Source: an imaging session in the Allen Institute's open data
# VIP interneurons slowly settle into a different pattern for each familiar picture

Show a trained mouse the same familiar picture again and again, and the VIP interneurons of its visual cortex seem to want little to do with it. Their activity dips after each flash and recovers in the blank that follows. In this mouse, that rhythm rode on something larger and slower. Each cell held a level of activity that depended on which picture was being repeated, and once those levels had settled, 67 cells together identified the picture, out of eight, nine times in ten. The pattern took about four seconds to settle, whereas the mouse reported a new picture in half a second. It also outlasted the mouse's interest in the task. The settled pattern seems to describe what has been on the screen lately, and comes too late to be the signal on which the animal acts.

## The circuit and the experiment

VIP cells, named for the vasoactive intestinal peptide they make, are a small class of inhibitory neuron concentrated in the upper layers of cortex. Other work has established that they mainly inhibit somatostatin interneurons, which inhibit them in return and also inhibit the dendrites of excitatory cells. An active VIP cell therefore tends to release its excitatory neighbours from inhibition. Running activates VIP cells (Pakan and colleagues, eLife, 2016), and high-contrast patterns suppress them (Millman and colleagues, eLife, 2020).

Here a two-photon microscope followed VIP cells in a 137-day-old female mouse, in four areas at once and at two depths in each, roughly 175 and 265 micrometres. Sixteen cells lay in primary visual cortex (V1), 27 in the lateromedial area (LM), 8 in the anterolateral area (AL) and 16 in the anteromedial area (AM). Activity means the fluorescence of the calcium indicator GCaMP6f, as a percentage above each cell's own quiet baseline. Differences are given in percentage points.

For an hour, a natural picture flashed for a quarter of a second every three quarters of a second. After typically twelve repeats it changed to another, and a prompt lick earned water. About 4% of flashes were omitted. The mouse knew these eight pictures from twelve earlier sessions. Five minutes of grey screen came before and after the task, and a 30-second film, played ten times, closed the session.

This mouse ran for 94% of the task and covered about 1.3 kilometres during the session. It caught 77 of 92 changes in the first 25 minutes, but only 5 of 119 in the last 20. It had not grown drowsy: its average speed rose from 23 to 35 cm/s and its pupil widened by 16%. The late period shows the circuit in an aroused animal that has stopped answering.

## Every cell has its pictures

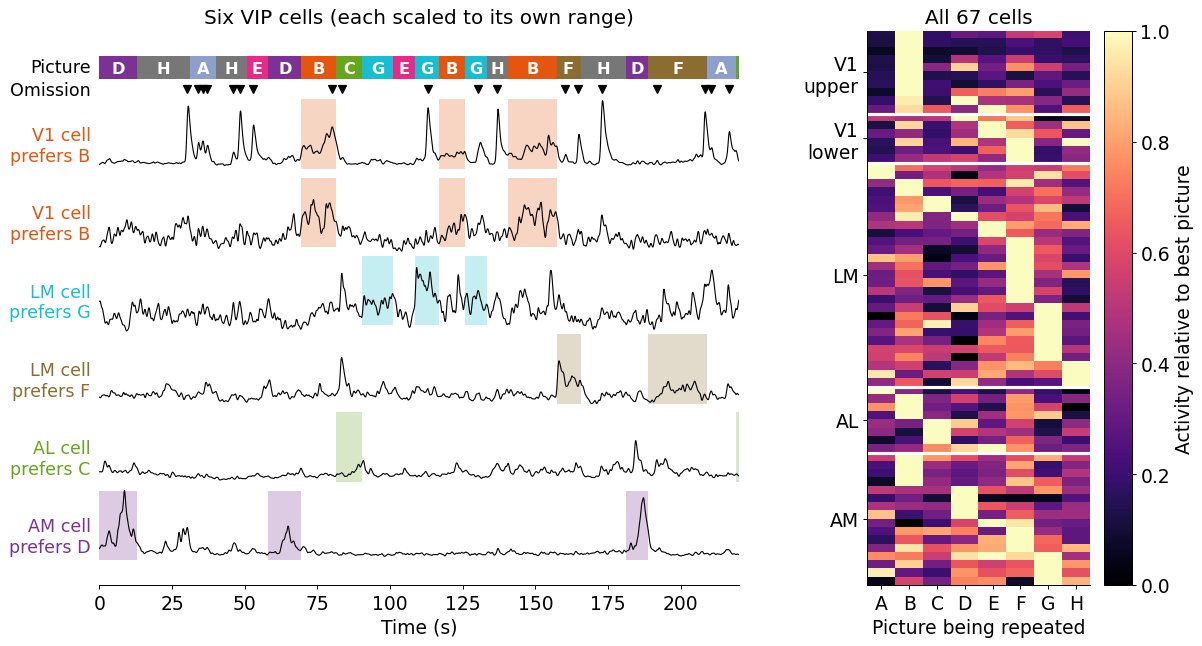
The traces on the left show six selective cells, shaded wherever their preferred picture was repeating. The map on the right shows all cells, with the pictures lettered A to H.

From the fifth repeat onward, all 67 cells depended on the picture more than shuffled picture labels could explain. The median cell sat at 18% during its best picture and 3% during its worst, with best and worst chosen early in the task and measured late. Half the cells favoured B or F. Preferences were graded and single cells were noisy. The picture accounted for a median 20% of a cell's variation from one series of repeats to the next, and 61% in the most selective cell.

The population was far more dependable. From the fifth repeat onward, its activity over one flash and the following blank identified the picture on 90% of held-out flashes, against 12.5% by chance. Each area alone managed 44 to 59%. Sustained levels mattered, for brief calcium transients alone identified only about a third of flashes. The pattern learned from the first half of the task still identified 85% of flashes in the last 20 minutes, after the mouse had given up and despite the changes in its speed and pupil.

Measured behaviour did not explain these preferences. Speed, pupil, gaze, licking and brain movement together identified only 17% of flashes, and every cell stayed selective once they were allowed for. Sixty-five stayed selective with all of the surrounding tissue's glow subtracted. No cell predicted the picture that would come next.

Earlier work on this task found VIP cells less selective than excitatory cells, and mostly suppressed by familiar pictures (Garrett and colleagues, eLife, 2020). The suppression was present here too: 49 cells dipped after each flash and only three rose. But a cell can dip at every flash and still sit several times higher during one picture than another. The probable mechanism is that each picture sets up its own balance of local excitation and somatostatin inhibition. If so, the release from inhibition that VIP cells provide falls on different parts of the circuit for different pictures.

## Neighbours in V1 agree

Eight of the ten cells in the upper V1 field, 183 micrometres deep, preferred picture B. They averaged 40% during that picture and 11% during the other seven. None of the six cells in the V1 field 88 micrometres deeper clearly preferred it, and most of those favoured E or F.

Pairs of upper V1 cells had similar preferences across the eight pictures, with a mean correlation of 0.69, and the deeper cells agreed among themselves too (0.53). Pairs spanning the two V1 depths reached 0.27, and pairs sharing a field in the higher areas only about 0.2. The fine VIP processes between the upper cells also favoured B, but the same eight cells kept their preference with that glow removed.

Neighbouring V1 cells look at the same part of the screen, so one guess is that picture B has little contrast there and suppresses them least. Position alone would not explain why the deeper cells favour other pictures. They may be a different VIP subtype or receive different inputs. With one field at each depth, this is a local observation and not yet a rule about layers.

## Each change brings a dip, and the new pattern builds through it

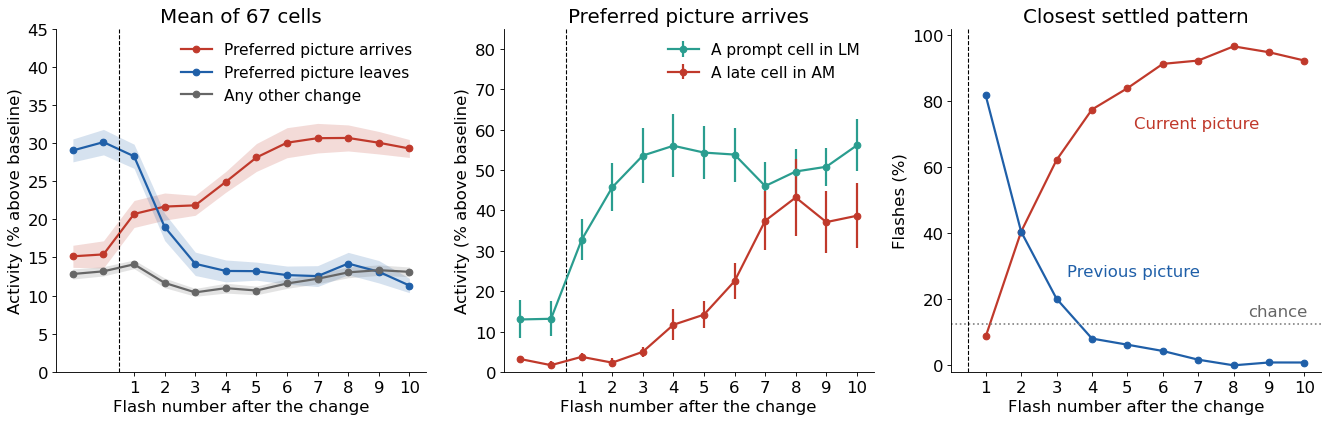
The figure follows 132 changes that the mouse ignored, running steadily at about 37 cm/s without licking, so that reward and stopping play no part.

When a cell's preferred picture arrived, activity stepped from 15% to about 20% on the first flash and stalled there through the third. It then climbed to 30% by the sixth flash, about four seconds after the change. Fifty of the 67 cells were more active on flashes seven to ten than on flashes one to three. When the preferred picture left, the fall was 87% complete by the third flash, while the rise was only 46% complete.

Much of that difference came from a dip that held back the rise and hastened the fall. When neither picture was a cell's favourite, activity sank from 13% to 10% by the third flash and recovered by the eighth; 53 cells dipped. Measured against this dip, the preferred picture's advantage grew steadily. By the third flash it was 61% formed on arrival and 77% gone on departure, a gap within the noise.

Cells differed widely. One LM cell was near its final level by the second flash. One deep AM cell stayed below 7% for three flashes of its preferred picture, then rose to 43% by the eighth. Preferences also shifted as cells settled: the picture that drove a cell best on flashes two and three later lost ground, from 25% to 20% by the tenth.

Judged against the settled patterns, the population indicated the new picture on 9% of first flashes, 63% of third flashes and 92% of sixth flashes. On the first flash it usually still indicated the old picture, probably because calcium lingers. Yet the brief change in activity over that flash and its blank identified the new picture 43% of the time. Assuming calcium fades over half a second, the first flash of a preferred picture drove about 70% of the final rise, before activity sagged and climbed again. A quick response thus precedes the settled pattern, and a sluggish indicator would hardly produce the second climb.

VIP cells in V1 are known to grow more responsive over seconds of sustained stimulation, while most somatostatin cells weaken (Heintz and colleagues, Nature Communications, 2022). That suggests a mechanism, untested here. A changed picture recruits fresh, unadapted inhibition that causes the dip. With repetition the inhibition tires, and the VIP cells that the picture excites escape.

## The omission ramp vanishes when the mouse halts

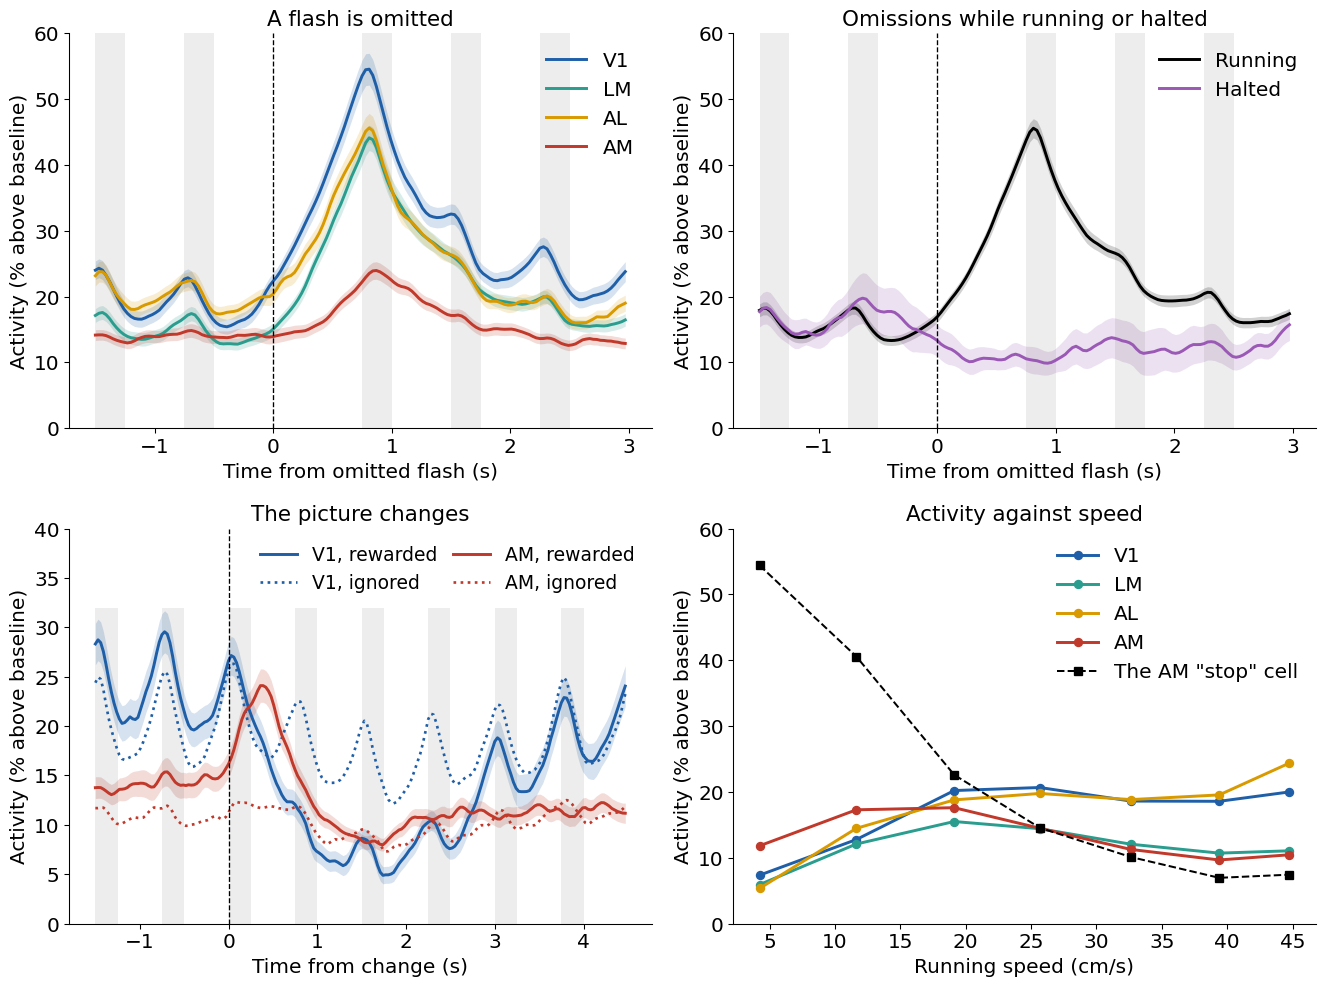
Grey bars in the figure mark flashes. The upper left panel shows the best-known behaviour of these cells. When a flash was omitted, their activity kept climbing until the next flash cut it off, peaking at about 0.8 seconds. Fifty-two cells rose reliably. The mean rise was 28 points in V1, 23 in LM, 20 in AL and 7 in AM. It was very unevenly shared: ten of the brighter cells supplied 64% of the total, two of them nearly all of AL's, and the median cell rose by only 7 points.

The ramp did not need the mouse to be playing. It averaged 18 points early in the task and 23 after the mouse had quit. It did depend on what the animal was doing at that moment, as the upper right panel shows. Across 152 omissions during brisk running, activity rose by 24 points. Across the 15 that fell while the mouse was nearly or fully halted, it fell by 3. Many halts followed a picture change, but omissions just after a change produced a normal 20-point ramp if the mouse kept running. The mouse was licking in 14 of the 15 halts, so licking may contribute, although 19 omissions with licking on the move still gave 15 points.

A simple reading is that running supplies a steady drive, each flash interrupts it, and an omission lets it through. In agreement, the long grey screen after the task doubled mean activity, from 18% to 36%, and cells with larger omission ramps tended to gain more (rank correlation 0.44). Electrical recordings in this task likewise suggest that omission responses in visual cortex are uninterrupted ramps (Nitzan and Buzsáki, Science Advances, 2025). The VIP ramp has been reported to carry no information about the missing picture (Najafi and colleagues, iScience, 2025). That held for most cells here, although in 11 its size depended on the picture even after allowing for their starting level.

## Running switches cells on, but faster is not better

Forty-nine cells were more active above 15 cm/s than below 8 cm/s. Only three showed the reverse, all in AM. Running raised V1 from 7% to 19%, while AM averaged 12% in both states. Most slow moments in the task involved licking, but 54 cells also leaned towards running on the grey screen that followed, which held under half a minute of slow movement.

The benefit largely ended at about 20 cm/s, as the lower right panel shows. V1 levelled off, and LM and AM declined. Away from licks and picture changes, and allowing for the picture and the time in the session, 21 cells became less active as speed increased and only two became more active. Twenty of the 21 lay in LM or AM. These relationships were mostly weak, but they run against the idea of VIP cells as speedometers. A drive that saturates once the animal is moving, perhaps from acetylcholine, would explain the plateau. The decline needs something more, possibly extra excitation whenever the mouse hesitates.

Success also quietened the circuit, probably because the mouse stopped to drink. After a rewarded change 56 cells were suppressed, and mean activity fell from 19% to 8%. After ignored changes it fell only from 15% to 13%.

## AM cells fire as the mouse brakes to answer

While V1 was falling on rewarded changes, AM briefly rose from 14% to 24%, as the lower left panel shows. The burst peaked 0.36 seconds after the change. That is just after the wheel had slowed halfway, at 0.27 seconds, and before the typical first lick, at 0.50 seconds, so water cannot have caused it. Six of 16 AM cells took part, as did six in LM, one in AL and none in V1. Ignored changes produced about a tenth as much.

The burst scaled with the braking. Away from omissions, AM rose by 7 points when the mouse braked hard before licking and by 1 when it slowed only gently. The occasion mattered too: stops for a real change gave 9 points and stops for a premature lick about 3. Stops without a lick were too few and variable to judge. Sideways movement of the brain accounted for little of the burst, although movement in depth was not measured. My guess is that AM receives a signal about braking, which a changed picture or the decision to respond strengthens.

One AM cell inverted the usual VIP rule altogether. It sat at 60% when the mouse was almost still and 9% during fast running. It did the same on the grey screens (52% against 6%) and during the film (85% against 14%), so it needed neither pictures nor reward. It may belong to a subtype that locomotion inhibits, but it is a single cell with an indistinct outline.

## The film's first play wakes cells that the task barely touched

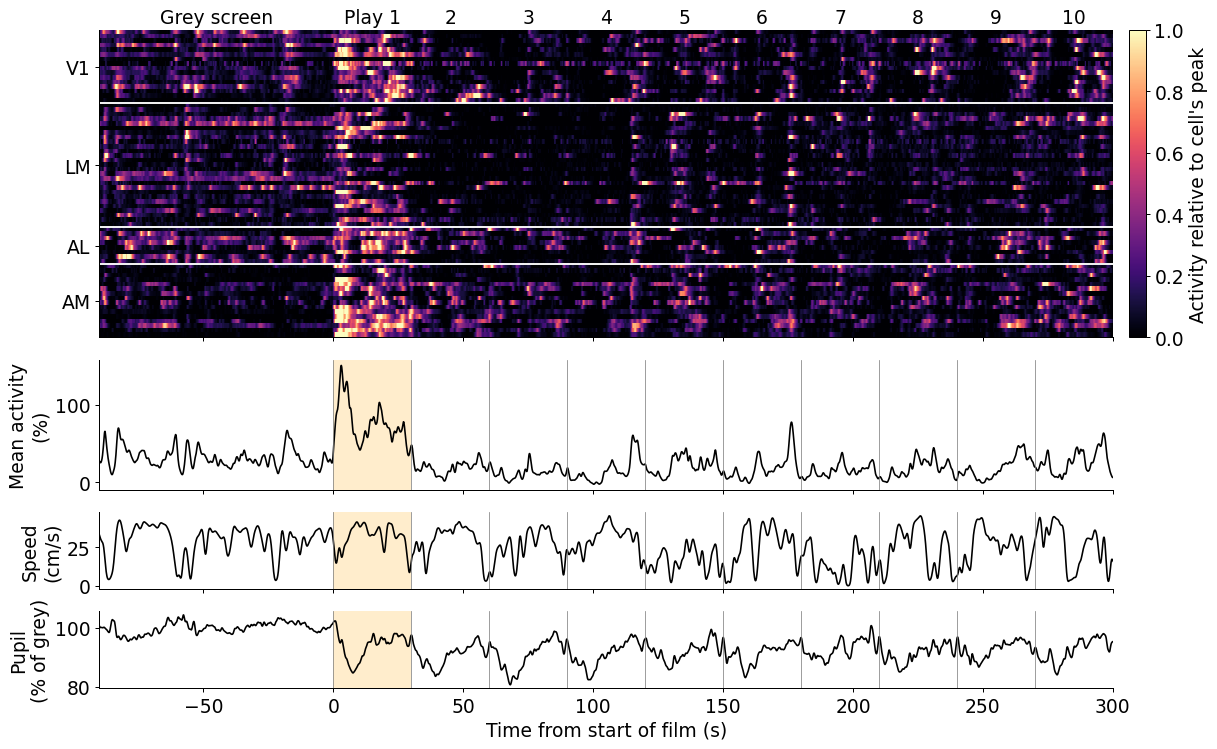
The strongest population response to any stimulus came after the task was over. During the film's first play, shaded in the figure, mean activity was 76%, twice that on the preceding grey screen and nearly five times the task average of 16%. On the second play it was 19%, and no later play exceeded about 26%. All 67 cells dropped from the first play to the second. LM nearly fell silent, going from 55% to 4%.

The mouse ran at 31 and 29 cm/s on those two plays, and comparing only moments of fast running left the difference intact. Its pupil was just 4% wider on the first play.

This was not the omission response writ large. A cell's extra activity on the first play was unrelated to its omission ramp (rank correlation 0.01), and AM, with the smallest mean ramp, responded as strongly as V1. Two AM cells averaged only 2% and 7% through the hour of flashes and ignored omissions. On the first play they peaked at about 440% and 570%, roughly eight and five times their highest peaks in the task.

Novel pictures are known to excite VIP cells (Garrett and colleagues, 2020), and somatostatin cells respond more as a stimulus becomes familiar over days (Hayden and colleagues, Journal of Neuroscience, 2021). A much faster growth of inhibition might end the surge. But the cells need not have recognised the film. The excess faded over about 40 seconds, much of it before any scene had repeated, and the mouse had probably seen the film on earlier days. An abrupt change of circumstances could be the trigger, although the equally abrupt start of the task gave only 30% over its first half minute. The surge was observed only once.

## What this adds up to

In this one mouse, repetition pushed VIP cells in opposite directions. Repeating a familiar picture built up a selective pattern over seconds, while a broad response to the film wore off within a minute. Running set how active most cells could be, and the AM cells departed from those in V1 in both their omission and their movement signals.

Neither somatostatin nor excitatory cells were recorded, so the mechanisms remain proposals. The main one makes a clear prediction. Somatostatin cells should respond strongly to the first flashes of a changed picture, and should fade from about the fourth flash, as the dip lifts and the late-rising VIP cells begin their climb.

